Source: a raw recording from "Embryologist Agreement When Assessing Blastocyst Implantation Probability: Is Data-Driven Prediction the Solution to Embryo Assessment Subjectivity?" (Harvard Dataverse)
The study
Embryologists and a data-driven model graded time-lapse videos of human IVF embryos for probability of implantation. The deposit has 143 recordings, each of one embryo in a microwell, with no treatment or control groups.

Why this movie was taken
It is one recording of the collection, made so that embryos could be assessed from video; it was not chosen for any particular event and may be uneventful. It shows one living human embryo in a round culture microwell of a time-lapse incubator (EmbryoScope-type, inferred). Grey is label-free transmitted light at one focal plane; there are no fluorescent markers. The large ring is the wall of the well. There are 467 frames, about 15.0 min apart (slightly uneven), from 1.4 h to 118.2 h on the instrument's clock: frame 100 = 26.3 h, 200 = 51.4 h, 300 = 76.4 h, 400 = 101.4 h. Clock zero is not stated (inferred: insemination). Pixel size, insemination method, culture conditions, and this embryo's grade and outcome are not given. The video was compressed, shrunk from 500 to 360 px, given one fixed linear contrast and not registered; corner labels are blanked. Abrupt whole-field changes of position, focus or brightness are probably from the instrument or dish handling.

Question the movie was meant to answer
What visible changes does this embryo undergo during culture, when do they occur, and what could an observer use to assess it?

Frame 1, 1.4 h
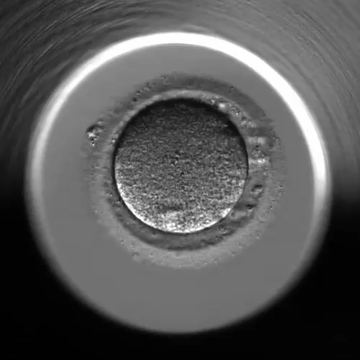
The system is a single human egg at the very start of development, still one cell about 1.4 h into the recording. Its cytoplasm holds the maternal mRNA, proteins and mitochondria that must carry it through the first divisions, because in human embryos the genome becomes strongly active only around the 4- to 8-cell stage. Around it lies the zona pellucida, a glycoprotein shell that holds the blastomeres together until hatching. In a normally fertilised egg, sperm-triggered calcium oscillations complete meiosis II and expel a second polar body; two pronuclei then form, followed by cleavage, compaction and a blastocyst with inner cell mass and trophectoderm. The recording tests whether and when this embryo passes those steps, the timing and symmetry an observer could grade.

At present the egg is round, smooth-edged and evenly granular, with no pronuclei and no furrow, as expected this early; fertilisation cannot yet be confirmed. Refractile granules and small bodies lie beside the egg on one flank, in or over the perivitelline space and zona; they may include a polar body or fragments, but none is clearly identifiable. Only scraps cling to the zona's outer surface, so the cumulus cells have been stripped already, which probably points to ICSI.

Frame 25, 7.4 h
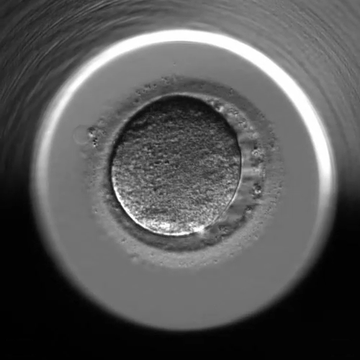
The egg is probably responding to activation, reshaping its cortex and possibly completing meiosis II, but it is still one cell without clear pronuclei. A small refractile body, absent at first, appears at its margin by 2.4 h, bulges into the perivitelline space by 3.4 h, and later sits lower against the surface and further along it. Its timing and place suit a second polar body, expelled as the meiotic spindle discards one set of maternal chromatids, but a fragment or focus change could look similar.

From about 5 h to 7.4 h the egg pulls back from the zona on the debris-bearing flank, widening that gap, and becomes slightly oval. Debris there keeps its place, so the egg itself has moved or deformed, probably through actomyosin tension in its cortex. Pronuclei typically become visible around 6–10 h after insemination, so their absence in this single plane is not yet a failure. Outside the zona, a clear vesicle has formed on the adhering scrap, probably membrane blebbing from a leftover cumulus cell.

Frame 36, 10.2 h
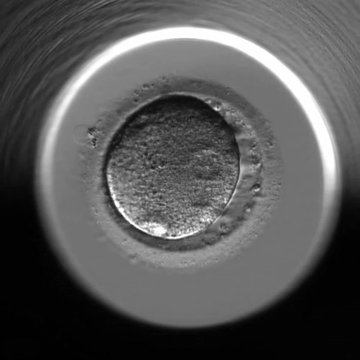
The zygote may now be building its first pronucleus. From about 9.2 h a faint rounded patch, ringed by slightly coarser texture, becomes discernible in the cytoplasm toward the wide perivitelline gap, and it persists to 10.2 h. A pronucleus forms when a nuclear envelope assembles around decondensing sperm or egg chromatin and excludes organelles, so a smoother disc within granular cytoplasm would fit. No sharp envelope or nucleolar precursor bodies are visible, though, and a single patch cannot establish normal two-pronuclear fertilisation; a local organelle cluster or an out-of-focus vacuole remains possible.

A few coarse granules also gather nearer the cell centre, perhaps as microtubules rearrange organelles. The egg fills slightly more of the space on the side opposite the gap, while the gap itself stays open, suggesting a modest change in shape or position rather than further withdrawal. The refractile body on the lower margin grows less distinct by 10.2 h, so its identity as a second polar body remains unproven.

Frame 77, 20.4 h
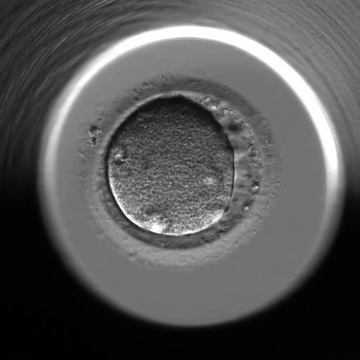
The zygote has carried its pronuclei through interphase and entered its first mitosis. The patch near the wide gap, only tentative before, sharpens by 16.7–18.7 h into a rounded disc with discrete spots inside, as expected for nucleolar precursor bodies, so it is almost certainly a pronucleus. From 15.4 h a fainter arc around other spots lies beside it, and by 19.0–19.2 h this too is a disc, pressed against the first toward the cell centre. Two-pronuclear fertilisation is therefore likely, although one plane cannot exclude a third pronucleus.

Both discs vanish between 19.2 and 19.5 h and the cytoplasm turns uniformly granular. Rising CDK1–cyclin B activity probably dismantled the envelopes together, freeing chromosomes for the spindle; a focus shift is unlikely, as the zona debris stays sharp. The coarse granules have meanwhile drawn toward the cortex opposite the gap, perhaps along microtubules. There a refractile body grows from about 17 h, is a smooth sphere by 19.2 h, as a vacuole or lipid body would be, and shrinks by 20.4 h.

The cell has narrowed, flattening beside the gap and becoming slightly angular at one end, which suggests changing cortical tension, but no furrow is visible.

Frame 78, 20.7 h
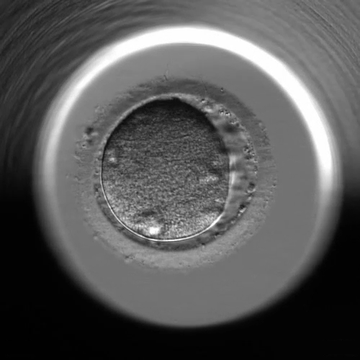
The zygote is still one cell, probably early in its first mitosis. No furrow has formed, which is expected: in other human embryos, cleavage usually follows pronuclear breakdown by about two to three hours. Over that time microtubules must capture and align the parental chromosomes before the spindle signals the cortex to build a contractile ring.

The well and embryo have shifted together and the focal plane has changed, so the altered cell rim, brighter spot at the lower cortex and blurrier granules opposite the gap cannot be read as cell behaviour. The new plane is still useful: it shows no pronuclear outline or aligned nucleolar precursor bodies, only granular cytoplasm with small bright patches near the gap. This modestly strengthens the case that the envelopes have broken down rather than slipped out of focus. The cell's oval shape, its slight angle at one end and the wide perivitelline gap all persist.

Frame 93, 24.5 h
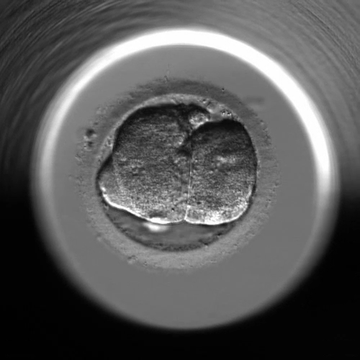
The zygote has completed its first visible cleavage. It stays one cell through 22.2 h, furrows from opposite sides at 22.5 h and is two blastomeres by 22.7 h, about 3.4 h after its pronuclei were last seen, a delay that supports mitotic entry then. Anaphase spindle signals probably activated RhoA, building an actomyosin ring that pinched the cell. Granular patches on opposite sides of the zygote end up one in each daughter, suggesting that the spindle ran between them.

Elongation pushes one daughter into the former wide gap, and space opens beneath the pair instead. Small fragments appear in the furrow by 23.0 h, probably shed by its unstable cortex. By 24.5 h the blastomeres press along a straight interface, probably through relaxing cortical tension and early adhesion, well before compaction.

The daughters look unequal, and the larger develops a side bulge with an internal line: a cortical lobe, fragment or overlap, not yet a third cell. The bright lower body lies outside the cells, strengthening a polar-body reading without excluding a fragment.

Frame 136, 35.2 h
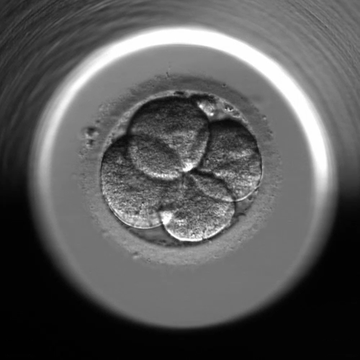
The embryo has completed its second round of cleavage, with each two-cell blastomere dividing separately. The larger is furrowing at 32.7 h, giving three cells by 33.0 h, and its sister divides by 34.2 h, giving four. The roughly 10 h between two and three cells leaves time for DNA replication, arguing against an abnormal direct split into three; the average in one cohort of transferred blastocysts was 10.4 h [PMC4074839]. The two divisions fall only about 1.2 h apart, so the cycles are still fairly synchronous.

At 31.7 h the larger cell looks uniform while its sister holds a cluster of central spots, possibly nucleolar precursors in an intact nucleus, so CDK1 activation may have come earlier in the larger cell. By 32.2 h the sister's spots have gone, and by 33.0 h it has rounded up, as mitotic cortical tension would predict, then divides. The four cells are fairly even, with little added fragmentation, and overlap at different depths.

The side bulge was gone by 26.2 h, favouring a transient cortical lobe. The flat interface also loosened into a cleft as the cells rounded and shifted, so early adhesion was weaker than I suggested.

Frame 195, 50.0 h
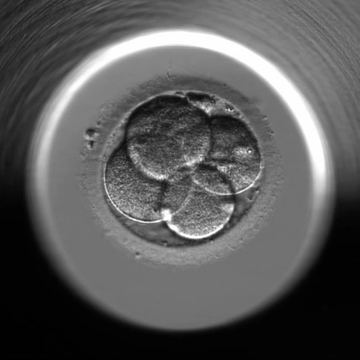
The embryo has now stayed at four cells for nearly 16 h, completing most or all of a long interphase rather than dividing again. This gap fits the known pattern in human embryos, where the two divisions producing four cells are followed by a longer cycle. The blastomeres are probably replicating DNA while drawing on maternal RNA and beginning the shift toward embryonic transcription, neither of which is visible here. A few dark spots in the middle of the left-hand blastomere at 40.2 h may be nucleolar precursors, but no clear nuclear outline supports this.

All four cells stay similar in size, with little new fragmentation. Their outlines still overlap at different depths, suggesting a roughly tetrahedral packing. By 50.0 h the left-hand cell has drawn slightly away from the zona and looks more compact, probably through rising cortical tension or shifting contacts; this could precede mitosis, but there is no furrow. A small refractile inclusion, perhaps a vacuole or lipid droplet, appears in the right-hand cell by 47.5 h and persists.

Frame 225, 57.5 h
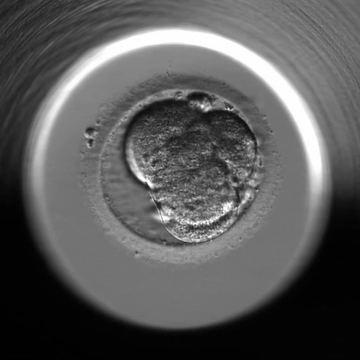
The embryo has begun its third cleavage round, then drawn its cells into unusually close contact. The right-hand blastomere divides by 50.5 h, about 16 h after four cells formed: a smaller rounded daughter sits above a rim of cytoplasm that becomes pale and out of focus. The lower blastomere is single at 50.8 h and shows two overlapping outlines by 51.0 h, so it has probably divided too. At 52.3 h, within one 15-minute step, granular cytoplasm withdraws from the left-hand blastomere, leaving a second arc and a pale rim that shrinks by 55 h. This is probably a third division with one daughter below the focal plane. Six cells are likely and seven possible; only the large upper blastomere shows no sign of dividing.

From about 54.5 h the cells form a tighter mass with blurred boundaries, and the perivitelline space widens. Contractile actomyosin at free surfaces, with cadherin adhesion at contacts, could produce this compaction-like state. In other human embryos compaction usually starts later, near 79 h [PMC9883889], so overlap of smaller cells may be hiding the boundaries. Rounded lobes remain at the outer edge, and faint boundary lines return from 57 h, so full compaction is not established. Small pale bodies at the right margin may be fragments.

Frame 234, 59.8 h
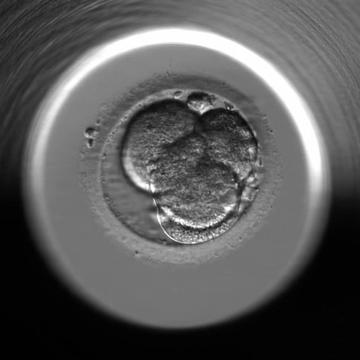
The embryo has loosened rather than continued compacting: blastomeres that looked merged from about 54.5 h regain separate outlines by 58.0–58.3 h and keep distinct clefts to 59.0 h. The compaction-like state I suggested was therefore transient, or partly an effect of overlapping cells. Mature compaction would normally hold cells together through sustained cadherin adhesion and contractility at their free surfaces.

Upper-left, upper-right, central and lower cells are now distinguishable, with the rim of another beneath the lower one. Five outlines in this plane are compatible with the six or seven cells already inferred, as the others would lie above or below. The oblique cleft between the central and lower cells deepens by 58.3 h, then softens by 59.5–59.8 h. Existing neighbours shifting in depth and re-flattening together would explain this; no rounding or furrow sequence supports a new division. The upper-left cell stays large and smooth, probably still undivided or in interphase, with little new fragmentation.

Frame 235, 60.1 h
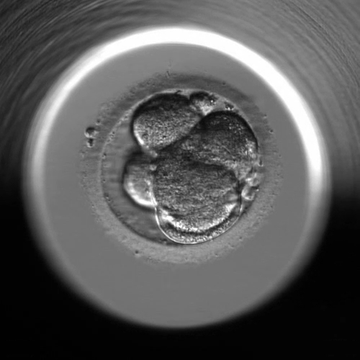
The large upper-left blastomere has divided, probably completing the third cleavage round. At 59.8 h it was one smooth, round cell; by 60.1 h a deep cleft has cut in from its free side, separating an upper daughter pressed toward the zona from a lower one partly hidden by the central mass. The cell was therefore probably already in mitosis at 59.8 h, rounded by cortical tension, rather than in interphase as I allowed.

An actomyosin ring probably closed between spindle poles aligned roughly along the zona, completing most of the ingression within about 15 minutes. Whether the cytoplasmic bridge has been cut cannot be seen. Tiny blebs sit at the cleft, probably from the strained cortex. The lower daughter looks smaller, but overlap prevents judging symmetry.

At least seven cells are now likely, and eight if the left-hand blastomere divided at 52.3 h. This cell divides about 9.5 h after the first of the round. Such a spread is ordinary: in one cohort of transferred human blastocysts the step from five to eight cells took 10.2 ± 8.7 h and ended near 62 h [PMC4074839]. The central and upper-right cells have also shifted, blurring their boundary.

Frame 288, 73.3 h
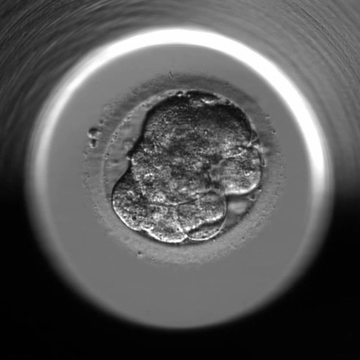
After the 60.1 h division, the embryo spends nearly 10 h in close contact with little visible cleavage, then enters a new burst of division. The deep cleft beside the upper-left daughters is nearly gone by 62.3 h, leaving a marginal notch that smooths by 64.6 h. Most likely mitotic cortical tension fell and the daughters flattened together through adhesion; furrow regression, which would leave a binucleate cell, cannot be excluded because their boundary is hidden.

Outlines stay joined but lobed through 69 h, so this is not full compaction. Between 70.1 and 70.6 h the large central cell gives way to a smaller rounded one with a new bulge at its side. From 71.6 h another cell swells into the formerly empty perivitelline space on the left, and by 72.4 h a cleft splits the lowest cell in two, a division completed within one 15-minute step. By 73.3 h several smaller cells line the lower margin while another protrudes on the right. This is probably the fourth round, starting about 20 h after the third. More than eight cells now seem likely, still with little obvious new fragmentation, though overlap prevents a count.

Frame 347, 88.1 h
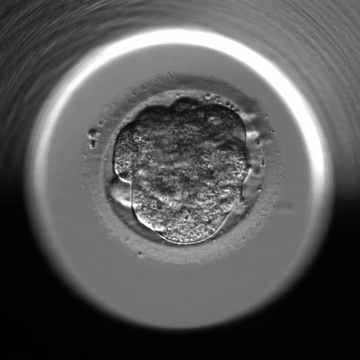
The embryo is compacting into a morula, but dividing cells repeatedly disturb its smooth surface. By 75.8 h the separate outlines seen at 73.3 h have merged into one mass. From 77.4 h a straight cleft cuts across its upper part, and between 77.9 and 78.1 h the lobes there give way to three smaller rounded cells; by 80.6 h they have been drawn back in, and the mass stays smooth through 83.1 h. They are probably mitotic cells or fresh daughters: cortical tension rounds them up and weakens contact, then falling tension lets E-cadherin contacts spread again. Temporary decompaction without division remains possible; in one series 60% of human morulae loosened and recompacted, under a third of them with cell division [PMC9883889].

This is more convincing compaction than the tightening at 54.5–57.5 h, because it covers nearly the whole embryo and comes near the usual time. Contractile free surfaces probably drive it, and would help sort inner from outer cells.

From 84.6 h the outline becomes scalloped, with a small upper lobe, and by 88.1 h a pale rounded protrusion emerges from a notch on the left, probably another division round or partial relaxation. A few small bodies remain outside the mass, perhaps fragments. No blastocoel is evident.

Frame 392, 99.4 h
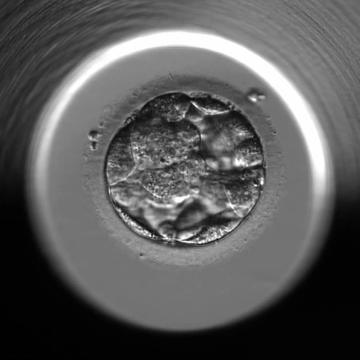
The embryo has begun cavitation, changing from a morula into an early blastocyst. Its surface is still being remodelled to 93.6 h: a pale, smooth, rounded lobe stands out on the left from 88 to 91 h, large granular cells take its place by 91.9 h, then several lobes ring the mass, probably through late divisions and shifting adhesion. By 95.6 h clear, angular spaces open between cells near the lower margin; by 97.6 h they enlarge there and toward the upper right, and by 99.4 h they undercut much of the mass.

Outer cells are probably becoming trophectoderm, sealing tight junctions and pumping sodium inward with Na⁺/K⁺-ATPase so that water follows. In mouse embryos, pressurised fluid pries contacts apart into small lumens that later merge; several separate-looking pockets here would fit, though they may connect out of plane. Swelling closes the perivitelline space and stretches some rim cells thin, without clear widening of the zona. The granular central-left cells may include future inner cell mass, but could be overlying trophectoderm.

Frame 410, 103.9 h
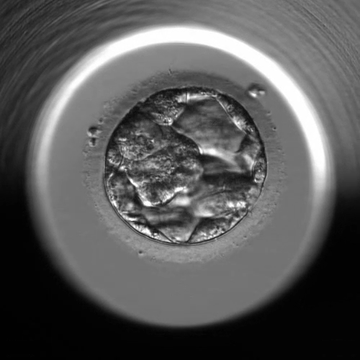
The young blastocyst goes through one cycle of expansion, contraction and refilling. Up to 101.2 h its fluid pockets enlarge and partly merge toward the upper right, while the embryo presses slightly outward on the zona. By 101.4 h, one 15-minute step later, it has shrunk away from much of the zona, about 12% narrower, or roughly a third less volume if near spherical, its outline lobed and its cavity nearly gone. Loss this fast suggests that fluid escaped through a breach in the trophectoderm seal, helped by actomyosin contraction, rather than that pumping merely stopped. A rounded cell in the right margin from about 100 h, perhaps mitotic, bulges outward at 101.2 h just before the loss and could mark a weak junction, but no leak site is visible.

Refilling is slower: a small clear pocket reopens by 102.2–102.4 h, and only by 103.4–103.9 h does the embryo again fill the zona, with a larger upper-right cavity. The junctions must therefore have resealed enough for sodium pumping to draw water back in. A compact granular mass on the left now projects into the cavity, strengthening the inner-cell-mass reading, although overlying trophectoderm may contribute.

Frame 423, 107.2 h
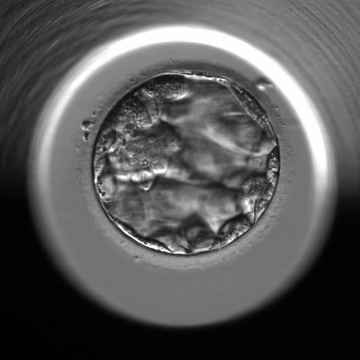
The blastocyst is now expanding steadily, with no collapse visible: its diameter grows about 15% in 3.3 h, roughly a 50% gain in volume if it is near spherical. The trophectoderm seal has therefore held since refilling, probably letting Na⁺/K⁺-ATPase-driven ion transport and the water that follows outpace leakage. Pressure now clearly deforms the zona, which widens and thins as its adhering scraps move outward; it has not been breached.

The cavity spreads beneath and beside the granular left-hand mass, and former lower pockets look more continuous. Outer cells line it as thin sheets or spindle-shaped profiles, as expected when a limited number of trophectoderm cells is stretched. A right-hand wall cell bulges inward around 106.2–106.7 h, then is less prominent, perhaps after mitosis, though no furrow is seen.

The mass stays anchored to the left wall but looks smaller and more sharply bounded by 107.2 h. Some of its earlier area was probably overlying trophectoderm now drawn aside, which supports an inner cell mass without settling its size.

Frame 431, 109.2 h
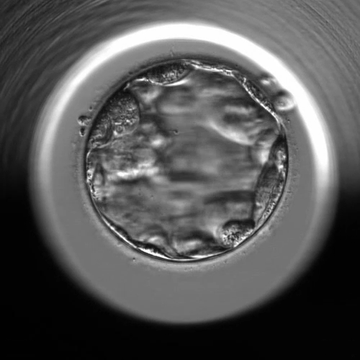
The blastocyst keeps inflating without a collapse, its diameter growing another 9–12% in 2 h, or roughly a 30–40% gain in volume if near spherical. The trophectoderm seal is therefore still holding while fluid pumping stretches the zona. The bulky upper and right-hand wall cells flatten into longer lens shapes, as expected when a fixed area of epithelium must cover a larger cavity. One lower-right cell instead rounds inward by 109.2 h, possibly entering mitosis.

From 107.9 h the left-hand mass loses its sharp central projection and breaks into blurred lobes, leaving a compact granular group clearest against the upper-left wall. This is probably inner cell mass, but cells may have moved out of focus as the embryo enlarged, so its size remains uncertain.

A rounded, clear vesicle appears beyond the upper-right rim between 108.4 and 108.9 h and persists. It could be trophectoderm herniating through a small zona opening, the first sign of hatching, or a bleb from the adhering scrap; no opening is visible.

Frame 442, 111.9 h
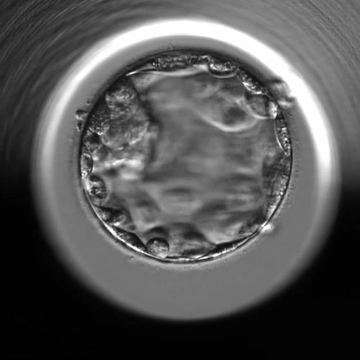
The blastocyst contracts slightly, recovers and expands again. Between 109.5 and 109.7 h, one 15-minute step, the embryo and zona together narrow by about 4%, roughly a tenth of the volume if near spherical, without the embryo leaving the zona. This could be a brief leak or a pulse of actomyosin tension. The loss is regained by about 110.7 h, and by 111.9 h the diameter is about 8% above its low point. That is close to the earlier pace, so the modest net gain of about 5% since 109.2 h mostly reflects this setback rather than failing pumps.

The trophectoderm keeps remodelling as it expands. The lower-right cell that had rounded inward flattens into the wall by 110.7 h, which suits mitotic exit, though no furrow is seen. A lower wall cell then bulges inward, and a small sphere stands there by 111.4 h, perhaps a mitotic cell or one being extruded. More short, rounded profiles line the left and upper-right walls, suggesting added cells, though a focal change could reveal them.

The left-hand mass regains a coherent, smoother border against the cavity by 111.9 h, strengthening the inner-cell-mass reading.

The clear vesicle outside the zona loses its round shape by 109.7 h, favouring an unstable bleb over steadily advancing herniation. A second small body appears beyond the lower-right rim and persists; hatching remains unproven.

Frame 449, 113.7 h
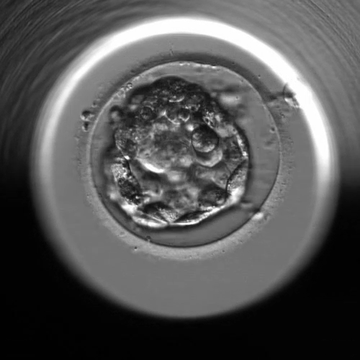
The blastocyst has collapsed, far more completely than in its earlier contraction at 101.4 h. Expansion had levelled off by 112.2–112.7 h; the embryo narrows by about 4% by 113.0 h, then loses most of its cavity by 113.2 h, within one 15-minute step and too fast for pumping merely to stop. Fluid probably escaped through a breach in the trophectoderm seal, driven by elastic tension and actomyosin contraction. A wall cell rounds up at the upper right by 112.7 h and another sphere stands by the probable inner cell mass at 113.0 h, perhaps in mitosis and locally weakening junctions, but no leak is visible.

The embryo peels first from the right and lower zona, then from the left by 113.7 h, ending about a third narrower, roughly 70% less volume if near spherical. Stretched wall cells recoil into rounded, crowded profiles. The zona also shrinks and thickens, showing that it had been elastically strained.

A strand still ties the embryo to the zona beside the lower-right outer body, making a trophectoderm process there plausible, though no opening is visible. At the upper right, rounded bodies stay outside the zona while the embryo withdraws, which argues against herniation at that point. By 113.7 h clear spaces beneath the compact, probable inner cell mass suggest early refilling.

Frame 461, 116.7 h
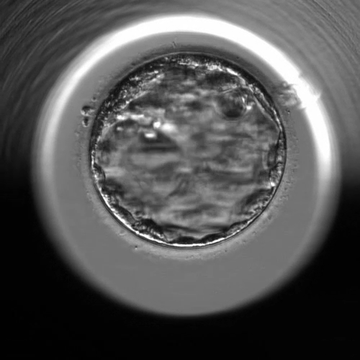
The blastocyst has refilled after its collapse, so the trophectoderm has resealed and kept enough pumping capacity to rebuild the cavity. Its diameter grows by about a third in 3 h, more than doubling its volume if near spherical. It presses against most of the zona by 115.2–115.7 h, then stretches the zona again. Most of the cavity was lost within about 15 minutes, with further shrinkage over the next half hour, whereas recovery takes hours, as expected if a leak empties the cavity but ion transport and osmosis must refill it.

Crowded, rounded wall cells flatten back into a thin lining. The probable inner cell mass spreads into a granular crescent against the upper-left wall, although refractile patches beside it leave its depth and size uncertain.

Two rounded bodies project into the cavity; the right-hand one fades by 116.2 h, but the upper-right one persists to 116.7 h. Such persistence favours an extruded cell or large bleb over a single mitosis.

The lower-right outer body becomes indistinct, and no herniation is visible, weakening the case for hatching there.

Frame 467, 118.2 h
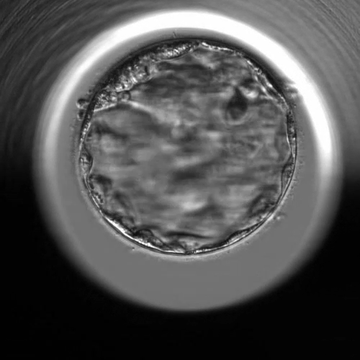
The blastocyst ends the recording fully expanded and still inflating, its diameter up about 11% in 1.5 h, or roughly 35–40% in volume if near spherical. That pace recalls its earlier fast expansion, so the second collapse left no obvious lasting damage to seal or pumping. The zona is stretched to a thin rim and its scraps ride outward. A small body is again visible beyond the lower-right rim, but no herniation is seen.

As refractile material beside the probable inner cell mass disperses or leaves focus, the mass resolves into a compact crescent of small, rounded cells. From 117.4 h a strand runs from its lower edge into the cavity, probably a cell process or adhesion stretched by expansion. The upper-right body becomes teardrop-shaped by 118.2 h, its tip toward the wall, suggesting a tethered cell or bleb.

The trophectoderm is thin, with scattered bulging cells. An observer could grade cleavage timing, asynchrony, compaction, collapses, expansion and both lineages; viability and implantation remain untested here.

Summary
The embryo begins on maternal stores inside an elastic zona, divides without obvious overall growth, then seals an epithelium that pumps fluid. Two probable pronuclei lie side by side at 19.0–19.2 h and are gone by 19.5 h. Actomyosin furrowing gives two cells by 22.7 h, and separate divisions give three by 33.0 h and four by 34.2 h. After about 16 h at four cells, a third round starts by 50.5 h and probably ends with the large blastomere that divides by 60.1 h. A fourth begins near 70.5 h.

Cell contact tightens briefly at 54.5–57.5 h, but convincing compaction, probably driven by cadherin adhesion and cortical contractility, comes at 75.8–83.1 h, interrupted by a burst of cell rounding near 78 h. Fluid spaces open from 95.6 h, probably as outer cells pump sodium and water follows. The blastocyst contracts abruptly by 101.4 h, slightly at 109.7 h, and collapses by 113.2 h, refilling each time, so its seal and pumping recover. By 118.2 h a thin trophectoderm and compact, probable inner cell mass line a stretched, thinned zona; hatching is not seen.

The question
The movie answers the question clearly for the main changes and their order, but only partly for assessment. An observer could grade pronuclear fading (19.2–19.5 h), first cleavage (22.5–22.7 h), the three- and four-cell stages (33.0 and 34.2 h), the start of the third round (50.5 h), the division at 60.1 h, compaction (75.8–83.1 h), cavitation (95.6–99.4 h), the contractions, the collapse and final expansion (118.2 h). Modest fragmentation, apparently unequal two-cell daughters and the appearance of both probable lineages can also be judged. In other cohorts, spontaneous collapse goes with lower euploidy and ongoing pregnancy rates [PMC10546075], so the 113.2 h event is worth recording.

The exact number of pronuclei, cell counts beyond four and inner-cell-mass size remain uncertain in one focal plane. Chromosomes, ploidy and implantation are not shown, and one embryo cannot reveal which features predict outcome.

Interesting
1. The blastocyst loses about a third of its volume by 101.4 h and about 70% by 113.7 h, with the main drop each time inside one 15-minute step, but recovers over hours. This could mean a brief junctional leak plus contraction, followed by resealing and pumping. I am confident of the asymmetry, but not of the mechanism. Imaging labelled ZO-1 and a fluid-phase dye, with Na⁺/K⁺-ATPase or myosin inhibition in donated embryos, could test it.

2. One large blastomere divides at 60.1 h, about 9.5 h after the first third-round division. This lag is close to the average in other human embryos [PMC4074839], so it may be ordinary asynchrony; unequal inheritance from the two-cell stage or a checkpoint delay could contribute. Both divisions are clear, but the cause is not. Three-dimensional chromatin imaging with lineage tracing could distinguish these.

3. A rounded body persists in the cavity after the collapse and becomes teardrop-shaped by 118.2 h. A wall cell had already rounded up in that region at 112.7 h, though continuity through the collapse is unproven. It could be a cell extruded by the embryo, perhaps an abnormal one, or a large bleb. Its persistence is clear, its identity uncertain. Membrane, DNA and caspase labelling, then sequencing any recovered cell, could decide.

